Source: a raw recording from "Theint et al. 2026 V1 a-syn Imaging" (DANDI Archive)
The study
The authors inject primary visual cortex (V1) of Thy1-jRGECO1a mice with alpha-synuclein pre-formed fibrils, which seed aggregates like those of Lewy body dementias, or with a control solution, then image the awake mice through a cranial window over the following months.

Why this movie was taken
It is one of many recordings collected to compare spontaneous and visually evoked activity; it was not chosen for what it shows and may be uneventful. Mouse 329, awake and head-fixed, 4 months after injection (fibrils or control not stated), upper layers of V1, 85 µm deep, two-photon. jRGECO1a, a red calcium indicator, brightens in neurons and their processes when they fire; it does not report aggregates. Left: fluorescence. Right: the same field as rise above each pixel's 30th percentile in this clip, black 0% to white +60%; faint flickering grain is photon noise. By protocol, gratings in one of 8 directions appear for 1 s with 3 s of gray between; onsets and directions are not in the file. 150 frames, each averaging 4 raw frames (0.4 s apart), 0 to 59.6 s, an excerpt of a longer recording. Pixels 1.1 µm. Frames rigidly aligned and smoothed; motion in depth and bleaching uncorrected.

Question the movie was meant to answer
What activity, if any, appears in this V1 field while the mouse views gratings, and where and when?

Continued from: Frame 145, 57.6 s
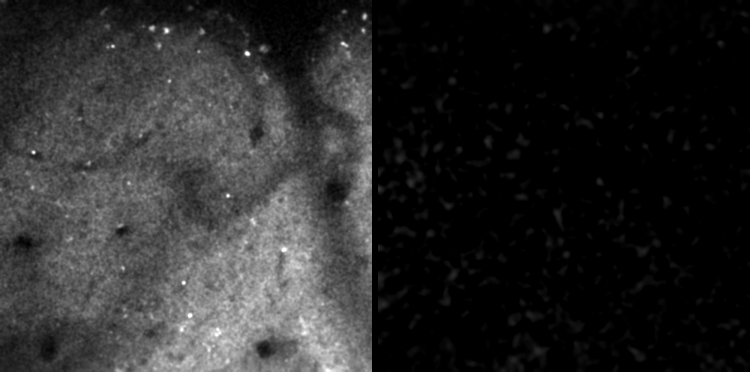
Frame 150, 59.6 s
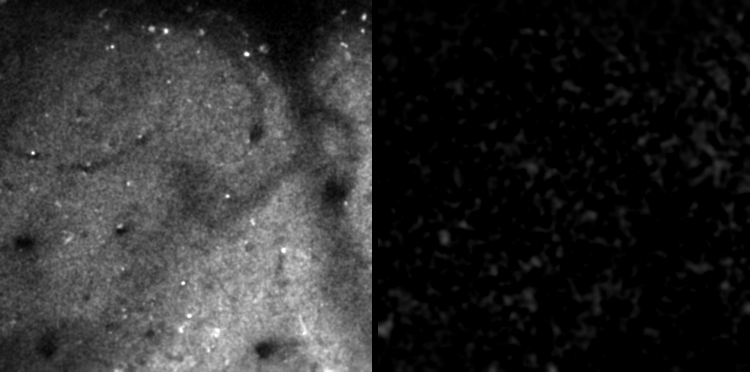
A small soma in the left neuropil fires just after the network reaches its quietest state so far. The diffuse signal fades to nothing by 58.4 s, though slow bleaching may add to this low point. The round cell then appears at 58.8 s as a ring with a darker centre, as when the nucleus excludes the indicator, and is brighter at 59.2 s, with a short taper that may be the base of a dendrite. A two-step rise of more than half its resting fluorescence, while the vessels around it hold still, is well explained by calcium entry during a burst. Its place and shape match the cell of 2.0 s, 32.4 s and 48.4 s. It is not the triangular neuron of 29.6 s, about 44 µm away, which stays silent here.

By 59.6 s only a faint arc remains, a normal loss for this fast indicator once firing stops. The neuropil meanwhile begins a weak shared rise, strongest toward the upper right, probably as common input returns. The excerpt ends before a peak is reached.

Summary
Superficial V1 neuropil is a mesh of dendrites and axons whose calcium follows both common inputs and the firing of individual cells. Here it repeatedly brightened and fell quiet. Sharp shared peaks came at 1.2, 5.2, 9.2, 17.2, 21.2, 29.2, 49.2, 53.2 and 57.2 s, all separated by whole multiples of 4 s. Other rises, near 12.0, 19.6, 23.6, 30.4, 34.8, 40.0 and 46.4 s, did not keep that beat. Near silence came around 28, 38.8, 42–44, 50.4, 54.4 and 58.4 s, although the mean also drifted down by about 6%, which may be bleaching.

Against this background, single neurons and processes fired briefly. A triangular soma in the left neuropil burst from 28.4 to 29.6 s and fired again at 30.8, 35.6 and 56.0 s. A different, round soma about 44 µm away fired at 2.0–2.4, 48.4 and 58.8–59.2 s, and weakly at 32.4 s. A third ring-shaped soma fired at 15.2–16.0 s, and a hooked process between the large vessels at 0–0.8, 7.2, 23.6 and 36.4–36.8 s.

Vessels and puncta stayed in place throughout, and the puncta kept their brightness as the neuropil around them rose and fell. The shared signals are therefore mostly calcium rather than movement or changing light.

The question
The movie answers much of it. Shared neuropil activity follows a 4 s rhythm, the period of the gratings. Averaged over 15 cycles, the signal peaks 1.2 s into each 4 s block counted from the start of the clip, about 8% above its trough. Thirteen cycles show a higher signal around that moment than later in the cycle. Periods near 4.0 s fit best. Two grating recordings from other mice have the same rhythm clearly, another from this mouse has it weakly, and a fourth does not; one black-screen recording has no significant 4 s rhythm. A visual response of the neuropil is therefore the likeliest source, as known from other work in mouse V1 (PMC5519560).

This rhythm accounts for only about a quarter of the variation. It was weak or absent between about 28 and 47 s, so most of the shared activity is probably spontaneous or linked to arousal, which can depolarise V1 (PMC5883328). The neurons that fired showed no consistent place in the cycle. Onsets and directions are missing, so no cell can be given a tuning. Without the treatment or a comparison group, nothing here bears on alpha-synuclein.

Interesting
1. The grating-paced neuropil response is strong in the first 10 s and from 49 s, but fades in between. Changing arousal, preference for some directions or adaptation could explain this; I am confident of the rhythm and unsure of the cause. Logged gratings with running speed and pupil size would separate them.

2. Two neighbouring somata fire repeatedly but almost never together, and the triangular one began its burst in a silent neuropil. They may prefer different gratings or fire spontaneously. I am confident that they are two cells, not about their tuning. Many logged trials with gray-only periods would test both.

3. The fine processes active together at 9.2 s lie about 50 µm from the round soma, around a spot that also brightens near 5, 11.6 and 17.2 s. They could be one neuron's tuft or axons sharing an input; the round soma was silent then, so they need not be its own. Sparse labelling, a z-stack and faster imaging could trace them.

